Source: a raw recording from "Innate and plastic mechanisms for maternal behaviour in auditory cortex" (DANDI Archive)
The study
The authors image calcium in excitatory or inhibitory neurons of the auditory cortex of female mice while playing pure tones, pup distress calls, or calls morphed to be faster or slower. They ask how much of the cortex's sensitivity to pup calls is innate, and how pup experience and oxytocin shape it.

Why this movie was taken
It is one recording of many, collected to compare sound responses across stages of maternal experience; it was not chosen for what it shows and may be uneventful. Mouse NV65 (C57BL/6) was a virgin female co-housed with a mother and litter while slowed pup calls were played, imaged in vivo 24 h after she first retrieved pups. Tempo-morphed calls (changed interval between syllables) were played during the recording; sound times are not stored. One grey panel shows two-photon imaging of a calcium indicator (type not recorded) in excitatory neurons; a cell brightens as calcium rises with firing. The clip is 228 frames, about 0.26 s apart, 0 to 58.11 s, from raw frames 425-658 of 1220. A 7-frame (1.8 s) running mean and smoothing blur brief events; flickering grain is photon noise. Contrast is fixed; motion and bleaching are uncorrected. Scale and depth are not recorded; the picture may be rotated or mirrored.

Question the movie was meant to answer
Do any excitatory cells change in brightness while morphed calls are played, and if so which cells, when and for how long?

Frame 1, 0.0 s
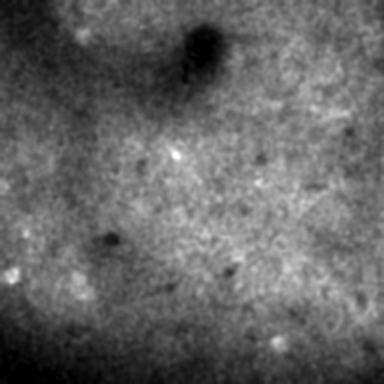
The tissue is the auditory cortex of a living mouse, where excitatory neurons sit in a dense felt of dendrites and axons, the neuropil, fed by blood vessels. When sound-driven input makes one of these neurons fire, voltage-gated channels admit calcium, the indicator binds it and the cell brightens, then fades over about a second as calcium is pumped out. The recording asks whether any cells respond to pup calls whose syllable interval has been changed, in a virgin that began retrieving pups a day earlier.

At this moment most of the population looks quiet. The neuropil glows diffusely, and a few somata show as faint rings around dark centres, as expected when indicator is kept out of the nucleus and resting calcium is low. A handful of compact bodies and one small, intense elongated spot stand out. They could be active, but one frame cannot separate firing from high indicator expression, and evenly filled bright cells are sometimes over-expressing or unhealthy ones. The elongated spot is probably a process or the edge of a cell. The large dark patch and its shadowy band are probably a surface vessel absorbing light, and the small dark spots probably capillaries, so cells beneath or beside them will be harder to read.

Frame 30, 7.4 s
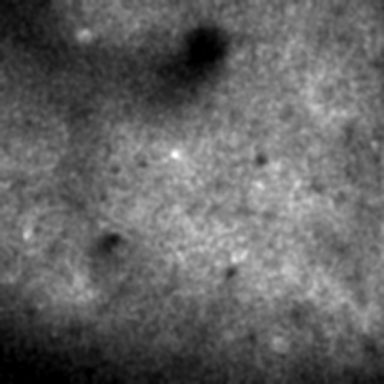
Two cells probably clear calcium left over from firing at or just before the start, while most of the population stays quiet. The brightest compact cell, at the left edge, peaks at about 0.5 s, has lost half its extra signal by 1.3 s and has sunk into the neuropil by about 2.5 s. The round cell near the lower right dims more gradually and is a faint disc by about 3 s. The capillaries keep their places and the fine pattern of tissue stays the same, so pumps removing calcium after a burst explain these declines better than loss of focus. Faint rings and gaps that come and go here vary no more than photon noise.

Near 6-7 s two puncta below the capillary right of centre brighten weakly together for about 1.5 s, as the neuropil rises by about 5%. They are small for somata, so they are probably dendrites or the caps of cells, perhaps sharing input with the processes around them. The small intense spot and the compact cell near the upper vessel persist, so the spot's brightness probably reflects indicator content or lasting high calcium. Without sound times, none of this can be tied to a call.

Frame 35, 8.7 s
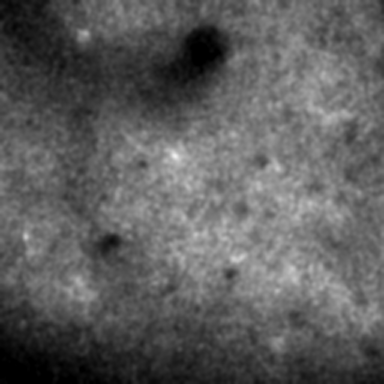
The excitatory cells show no calcium rise; instead the felt of dendrites and axons around them quietens a little. The neuropil falls by about 9% between 6.5 and 8.7 s, and the two puncta below the capillary right of centre return to their usual faint level. A shared fall across so many processes fits declining local activity, although a small change in focus or illumination could also dim everything together.

The small intense spot loses part of its signal over the same time, so a modest fall of calcium in that process is possible. The soft dark disc in the central neuropil and the weaker contrast of the capillaries are no larger than photon noise produces elsewhere in the tissue, so they do not show that a different slice of cortex has come into view. The faint lower-right disc and the cell near the upper vessel persist without a transient. No response to a call is visible here.

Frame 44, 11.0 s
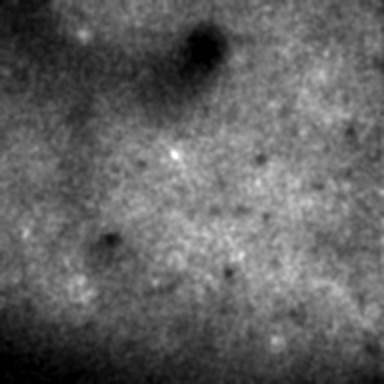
The excitatory cells still show no clear firing onset, while the local neuropil recovers from its dip. Neuropil brightness is lowest near 8.7-9.5 s and is back near its usual level by 11.0 s, and the small intense spot regains its peak by about 10 s. A slow, shared return of this kind could reflect background activity rising again in many fine processes, but a single spot following it does not identify firing.

One punctum below and to the right of the lower-left vessel brightens weakly from about 10.2 s. It is far smaller than a soma, so it is probably a dendrite or the cap of a cell, and it is too faint to call active on this evidence alone. The lower-right cell stands out slightly more by 11.0 s, within what noise and the brighter surroundings could produce. The cell near the upper vessel stays steady, and the capillaries keep their places, so nothing here can be assigned to a call or to a depth change.

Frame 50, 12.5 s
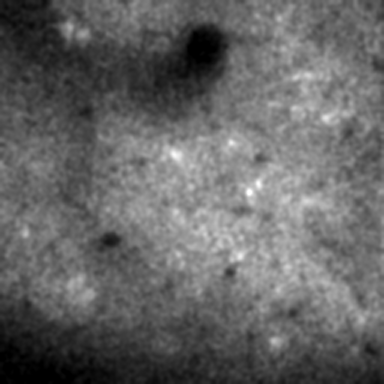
Several cells and fine processes probably begin to raise calcium together. A compact body beside the steady cell near the upper vessel brightens from about 11.5 s and is distinct by 12.3 s. Two adjacent puncta strengthen below the capillary right of centre, the lower one becoming the brighter by 12.5 s, and a third spot just begins to rise above and left of that capillary. Thin streaks and a spot emerge on the upper right, and the neuropil grows slightly brighter than its usual level.

Shared input, arousal or a sound could recruit scattered neurons in this way. The neighbour of the new compact body hardly changes, and the capillaries remain in place, so the same slice of cortex is probably still in view. The puncta and streaks are small for somata and are probably dendrites, which even a slight depth change could bring up, so they are weaker evidence than the compact body. The lower-right cell holds steady, so the recruitment is selective. With sound times missing, its cause cannot be named.

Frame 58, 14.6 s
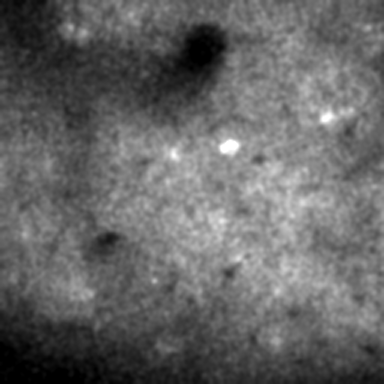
One compact body, above and to the left of the capillary right of centre, now gives the strongest candidate calcium rise so far. It brightens steeply between about 12.5 and 13.8 s and fills out to an oval of soma size. Its centre then reaches the display's ceiling, so its apparent steadiness to 14.6 s could hide further change. The capillary beside it stays, as expected if firing loaded this cell with calcium. The averaging window is about as long as the rise, so the true onset was probably abrupt.

The body beside the cell near the upper vessel peaks at about 13.1 s and then dims while its neighbour stays unchanged, a rise and fall that suits a brief burst followed by clearance. The two puncta also fade by about 14.1 s. A further body on the upper right starts to brighten at about 14.3 s. The fine pattern of tissue begins to differ slightly by 14.6 s, so a small movement may be starting, and the last of these onsets is less secure than the first.

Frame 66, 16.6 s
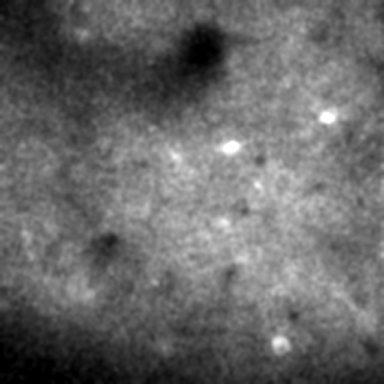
The round lower-right cell joins the active group: it stays a faint disc until about 15.6 s, lifts by 15.9 s and brightens steeply by 16.4-16.6 s. It faded from a bright state at the start of the clip, so renewed firing is probable, with its dimmer patch perhaps the nucleus. The upper-right body fills out and stays bright, and the body by the capillary remains very bright, both near the display's ceiling. The neuropil is now about 9% above its usual level, so activity may be rising in many processes.

The cortex really moves at this point. From about 15 to 17 s it swings sideways by a small fraction of a soma's width, and its fine pattern is least like the rest of the clip at about 16.4 s, more than this slide alone would explain, so it probably shifts in depth too. In other work, axial shifts of a few microns barely change a soma but strongly change submicron boutons (PMC7318612). The small spots that flash only now, at the centre, near the lower-left vessel and beside the upper vessel, are therefore uncertain, whereas the somata are better candidates for calcium.

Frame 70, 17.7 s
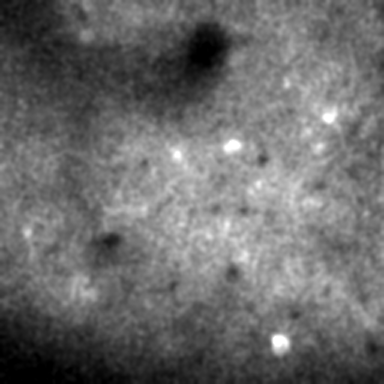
The lower-right cell probably carries high calcium from recent firing. It brightens until about 17.2 s and stays there to 17.7 s, its dimmer patch, possibly the nucleus, largely filling in; part of the cell reaches the display's ceiling, so the flat top may hide a sharper peak. The climb is about as long as the averaging window, so the underlying rise could have been much more abrupt. The fine pattern of tissue is regaining its usual appearance after the movement at 16 s, yet the cell is near its brightest, which argues against refocusing as the main cause.

The neuropil reaches about 12% above its usual level, its highest so far, as if many local processes were active along with the bright somata. The very bright body has lasted about 4 s and is also clipped, while the upper-right body begins to shrink, probably through calcium clearance. The central punctum and the one near the lower-left vessel have faded with the end of the movement, so they may have been processes crossing focus.

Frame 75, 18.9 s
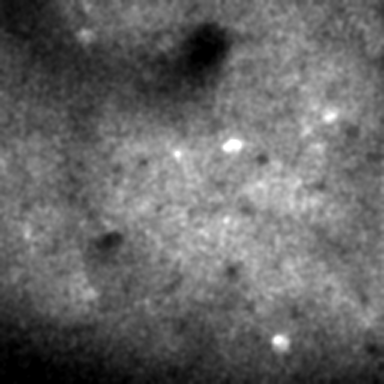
The lower-right cell is probably clearing calcium after its burst. It holds its peak until about 17.9 s, then dims steadily to 18.9 s. Its dimmer lower patch, possibly the nucleus, shows again, while the opposite side stays bright. The fall is slower than the rise, as expected when channels load calcium quickly and pumps remove it more gradually, although averaging stretches both phases. The whole episode has lasted about 3 s and the cell is still well above its earlier faint level.

The tissue remains displaced slightly sideways, but its fine pattern is close to normal, so loss of focus is a poor explanation for this steady fall. The neuropil also starts to fall back from its peak, and the upper-right body goes on weakening, so the shared activity is probably subsiding. The very bright body hardly changes, now about 5 s after brightening. Sustained firing or slow clearance could keep it bright; strong indicator filling alone would not explain why it was absent before 12 s.

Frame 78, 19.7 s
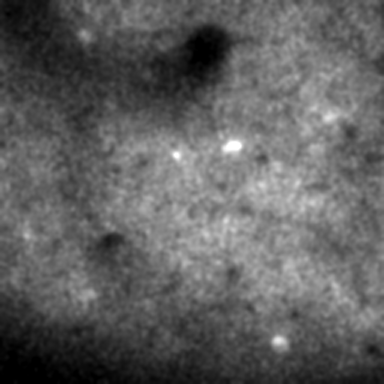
The lower-right cell probably goes on clearing calcium. It dims steadily from 18.9 to 19.7 s, extending a decline of nearly 2 s and passing half its peak gain at about 19.5 s, yet keeps its round outline and the brighter crescent beside its dimmer patch, possibly the nucleus. An even loss of signal with the shape preserved fits falling calcium better than the cell leaving the plane.

The upper-right body passes half its gain at about 19.2 s and is a soft smear by 19.7 s, about 5 s after it began to brighten. The neuropil drops back toward its usual level over the same second or two, although the tissue stays at about the same sideways position, so a general decline of activity probably accounts for all three.

The very bright body stays bright, so its calcium, or its firing, outlasts that of the other two. The capillaries show no change beyond noise, and no cell shows a new calcium onset.

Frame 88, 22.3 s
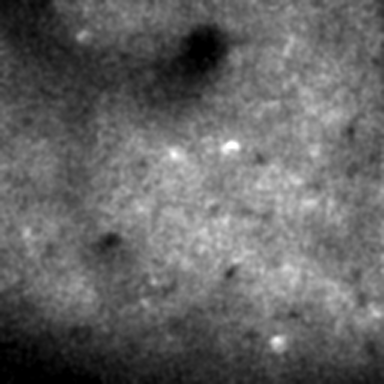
The lower-right cell and the upper-right body lose most of their extra signal, while the cortex probably makes a second, smaller movement. The upper-right body has merged into the neuropil by about 20.5 s. The lower-right cell dims further to about 21.0-21.5 s, completing a decline of roughly 3 s that fits calcium being cleared, then brightens again by 22.3 s. That lift begins as the tissue is returning to its usual position, so it is not yet a secure second response.

The fine pattern of tissue is unusual at about 20.5-22 s: a thin, dark capillary-like line lengthens across the centre by 21.5 s and partly fades by 22.3 s, and the cortex slides back sideways to where it lay early in the clip. This displacement is weaker than the one at 16 s.

The very bright body stays bright almost 9 s after its rise, but narrows to an arch with a notch beneath, perhaps the edge of a nucleus. Persistence through both movements favours lasting high calcium over a structure passing through focus.

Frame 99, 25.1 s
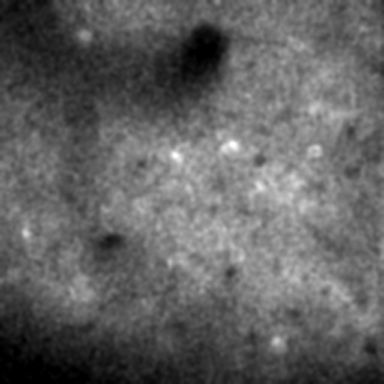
The lower-right cell probably fires again, its second candidate episode since 16 s. The lift seen at 22.3 s grows into a clear peak at about 23.3-23.6 s, then the cell dims to a soft disc by 25.1 s, probably as calcium is cleared. A small elongated body below and to the right of the lower-left vessel follows nearly the same course: it appears at 22.3-22.8 s, peaks at about 23.6 s and is gone by 25.1 s. The neuropil also rises by about 7% and falls again. The fine pattern of tissue has returned to that of the first 10 s, so shared input fits this coincidence better than a passage through depth.

A ring-shaped soma, probably with its nucleus dark, brightens on the right from about 24.3 s and is clear by 25.1 s. Because the plane is the usual one, a calcium rise in the cytoplasm around the nucleus is more likely than refocusing. The very bright body stays bright to about 24.5 s and then starts to dim, as expected once firing stops and pumps catch up.

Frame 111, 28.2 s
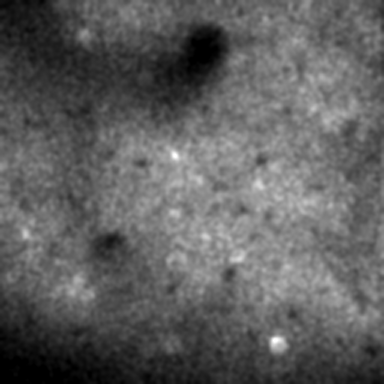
The lower-right cell probably fires a third time. It stays a soft disc until about 27.1 s, then brightens steeply by 27.6 s and further by 28.2 s, with its round outline intact, as expected if channels admit calcium quickly. A compact spot left of and below the lower-left vessel brightens by 25.6 s, is strongest around 26.4-26.9 s and fades by 28.2 s, a second candidate. The ring-shaped soma on the right peaks at about 25.6 s and is lost by about 27 s, completing a brief episode.

The very bright body now loses its signal smoothly: it is at half by about 26 s, a thin arch by 26.5 s and gone by about 27.6 s. The fine pattern of tissue matches that of the first 10 s, when this body was invisible, so it probably did not leave focus. A cell that fired or held calcium for about 12 s and then cleared it over roughly 3 s explains this better. Such a long plateau is unlike a brief sound response and could reflect sustained firing or impaired calcium handling.

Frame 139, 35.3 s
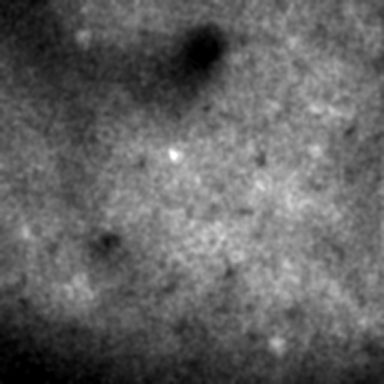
The lower-right cell probably clears the calcium from its third episode. It peaks at about 28.5-28.9 s, passes half its gain by 29.7 s and is a soft disc by about 30.5 s, a decline of roughly 2 s with its outline preserved. From then to 35.3 s it holds a nearly constant level, somewhat brighter than the faint disc seen around 8-10 s, so some calcium may remain raised or low-rate firing may continue. No fourth episode appears.

A punctum below and right of the lower-left vessel brightens at about 31.5 s, peaks near 32.3 s and is gone by about 33.8 s. It also brightened at about 10.8, 15.4 and 22 s, so a small dendrite or cell cap may be active repeatedly; the plane is steady this time. As the interval ends, the spot where the ring-shaped soma lay on the right begins to brighten. The very bright body has not returned although the same slice of cortex remains in view, which supports calcium clearance over defocus.

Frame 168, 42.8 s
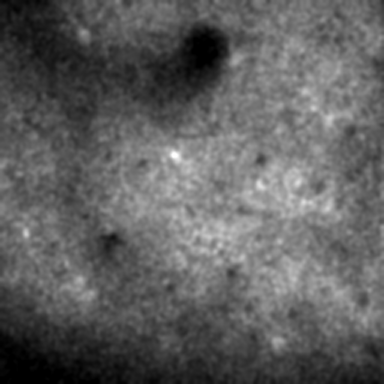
The soma on the right, which showed as a ring near 25 s, probably fires again. It brightens from about 35.3 s, becomes a compact, very bright body by 36.4-36.6 s, loses half its gain by 37.9 s and trails away by about 41 s. A fast rise and slower fade suit firing followed by calcium clearance, and the fine pattern of tissue stays constant, so focus is an unlikely cause. This second appearance in the same place makes it one of the better candidates for repeated activity. The neuropil rises by about 4% at the same time.

A second soma, below and right of the capillary right of centre, brightens as an irregular patch from 39.7 s, peaks at about 41 s and has faded to a dim ring by 42.8 s. Since the plane is steady, this is also probably a calcium rise of 2-3 s, and the ring is the same cell near rest with its nucleus dark. The lower-right cell shows no fourth episode and dims slowly to its faint disc by 42 s, perhaps as residual calcium is cleared.

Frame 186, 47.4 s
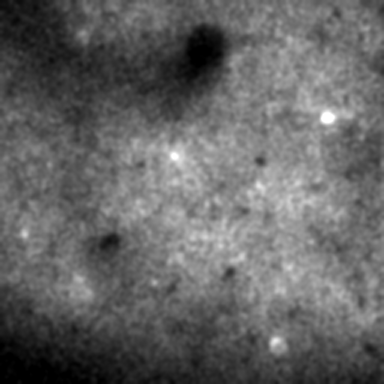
Two excitatory cells probably fire near the end of this interval, the upper-right one first. The upper-right body brightens from about 46 s, is clear by 46.3 s while the lower-right cell is still a faint disc, and is intensely bright and compact by 47.4 s. The lower-right cell then brightens abruptly at 47.1-47.4 s with its dimmer patch still visible, probably its fourth episode. Averaging blurs both onsets equally, so the lead of about 1 s is probably real. Shared input could still drive both if the lower-right cell needs longer to reach threshold, or the near-coincidence may be chance.

A compact spot left of and below the lower-left vessel brightens from 44.3 s, stays bright to 45.8 s and fades by 46.6 s. It lies where the candidate at 26 s did, so the same small structure was probably active twice. A punctum left of the lower-central capillary flashes weakly at about 44.3 s. The fine pattern of tissue remains constant, so these rises are better explained by calcium than by refocusing. None can be tied to a call.

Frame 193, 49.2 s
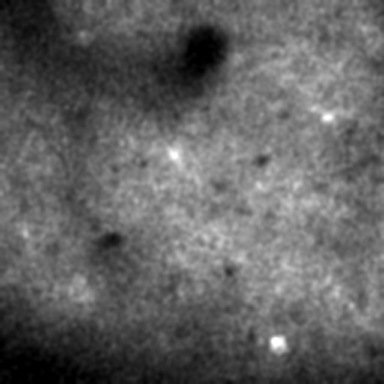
The lower-right cell probably keeps firing or retains calcium in its fourth episode, while the upper-right body, which rose first, also falls first. The lower-right cell brightens quickly to about 47.9 s, its dimmer patch largely fills in, and it stays near peak to 49.2 s; parts of it reach the display's ceiling, which may flatten the top. The upper-right body holds to about 48.4 s, then shrinks to a small spot among thin streaks by 49.2 s. Since it started about a second earlier, its earlier fall does not require faster calcium clearance: the two episodes may be of similar length.

The fine pattern of tissue does not change, so defocus is a poor explanation for the fade of the upper-right body, and the neuropil is about 4% brighter near 47 s, as in earlier moments when somata were active. The small intense spot spreads into a faint halo with a thin extension, which supports the early guess that it belongs to a neurite. No other soma joins in.

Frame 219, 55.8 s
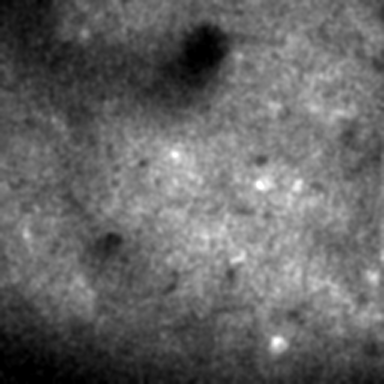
The lower-right cell probably clears the calcium from its fourth episode and then fires a fifth time. It dims from 49.2 s to a soft disc by 51.5 s, rebrightens from about 52.2 s, is intense from 53 to 54.8 s, and is fading by 55.8 s with its dimmer patch visible again. At about 4 s this is its longest bright phase, so it probably fired over a longer time or more than once. The upper-right body, nearly gone by 50.2 s, does not rejoin it, so any shared drive was not repeated in both cells.

New candidates appear late and in sequence. A punctum below the capillary right of centre rises at about 54.3 s and is bright by 54.8 s, a spot near the right edge strengthens from 54.3 to 55.8 s, and a second punctum beside the first emerges by 55.8 s. The two puncta lie about where a weaker pair brightened near 6 s. The fine pattern of tissue stays constant, so active dendrites or cell caps are more likely than processes drifting into focus. The neuropil is also slightly brighter, by about 4%.

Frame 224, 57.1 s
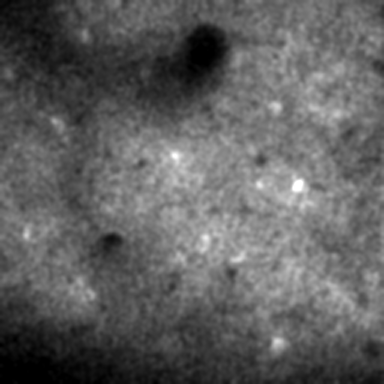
The lower-right cell probably goes on clearing calcium from its fifth episode: it dims steadily from 55.8 to 57.1 s and keeps its round outline, as in its earlier declines.

The two puncta below the capillary right of centre now move in opposite directions. The left one shrinks by 56.3 s to a small point and is weak by 57.1 s. The right one strengthens quickly to 56.3 s, then stays intense, reaching the display's ceiling. It lies at the lower edge of the soma that brightened near 41 s, so it may be a process or cap of that cell. The capillary above holds its place and the fine pattern of tissue stays close to normal, so separate calcium rises, the left one earlier and already clearing, are more likely than a tilting plane trading one for the other.

The right-edge spot fades from 55.8 s and is nearly gone by 56.6 s, a bright phase of about 2 s that suits a brief calcium event. A small process on the left and two further structures, one on the upper right and one above and left of the lower-central capillary, begin to brighten from about 56.3 s, so activity is spreading to new places.

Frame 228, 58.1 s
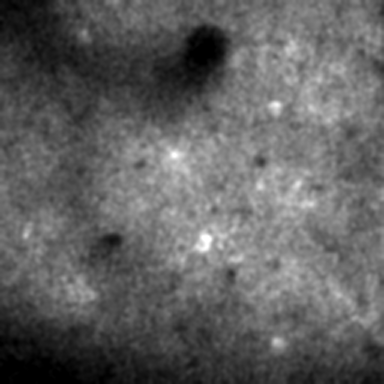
A cell or thick process just above and left of the lower-central capillary probably starts a calcium rise as the clip ends. It is a faint streak until 57.6 s, then brightens abruptly by 57.9 s and is intense by 58.1 s, filling out into an irregular body. The capillary beside it holds its place and the wider tissue pattern stays close to normal, which favours firing, but without a decay phase a local change of focus is not excluded. A compact spot on the upper right also strengthens to the last frame, more gradually.

The right punctum stays intense to 57.3 s, then collapses to a weak streak by 58.1 s, while the capillary above it remains. Its bright phase of about 2 s is little longer than the averaging window, so the underlying event was probably brief. The left-hand process fades with it; shared input or a small movement could explain that.

The lower-right cell remains a soft disc after its fifth episode. Its repeated rises are the clip's strongest evidence of firing, though none can be tied to a call.

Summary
Excitatory neurons of the auditory cortex report their firing here through calcium: spikes open calcium channels, the indicator brightens, and pumps then restore the dim state. Activity in somata was sparse. The round lower-right cell, already bright at 0 s, faded and then probably fired in five episodes: about 16-21, 22-25, 27-30.5, 47-51.5 and 52-57 s, rising about as fast as the averaging allows and declining over 2-3 s. The upper-right body was bright at about 14.3-20 and 46-49.5 s. A soma on the right brightened at about 24-27 and 35-41 s, a second one below and right of the central-right capillary at 40-43 s, and a body near the upper vessel at 11.5-16 s. A body beside a capillary held high signal from about 13 to 25 s and then faded smoothly by 27.6 s. Two puncta below that capillary brightened near 6 and 55-57 s, and two structures were rising as the clip ended. The neuropil rose by about 12% at 18 s and 7% at 23 s. The cortex clearly moved only at about 15-17 s, and less at 20.5-22 s; otherwise the same slice stayed in view, so most rises are better explained by calcium than by focus.

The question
The movie answers this partly. At least one excitatory cell, the lower-right one, very probably changed calcium: it peaked near 17.5, 23.5, 28.7, 48.5 and 54 s for about 2-5 s each, and was faint at 8-15 s and 42-47 s. All but the first of these peaks fell clear of the largest movement, and the first stayed high after the tissue pattern had recovered. The upper-right body (peaks near 16 and 48 s), the right-hand soma (25.6 and 36.6 s) and the soma at 41 s are good further candidates; the small puncta are weaker ones. The body bright for 12 s changed too, but too slowly to look like a brief sound response. Whether any cell responded to morphed calls is not answered: sound times are missing, no unmorphed calls are available for comparison, and averaging blurs onsets.

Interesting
1. The lower-right cell's peaks fall 5-6 s apart within two groups, separated by a gap of about 20 s. This could reflect call spacing, a state-dependent rhythm or chance. Confidence is low with five episodes. Aligning the full recording to sound times, and recording in silence, would test it.

2. The upper-right body rose before the lower-right cell both times it was active, by about 2 s near 15 s and about 1 s near 47 s, but stayed dim in that cell's other three episodes. They may share some input without being locked together, or the order may be chance. Confidence is low. Unsmoothed, motion-corrected traces over many trials would show whether they correlate.

3. Several somata and the neuropil brightened between 11.5 and 18 s, around the one clear movement of the cortex. The mouse may have moved or become aroused, which could shift the tissue and also raise activity (low to moderate confidence). In other work, locomotion raised ongoing auditory cortical activity and on average reduced sound responses (PMC10499203). Filming the body and adding a calcium-insensitive fluorophore would separate firing from focus.

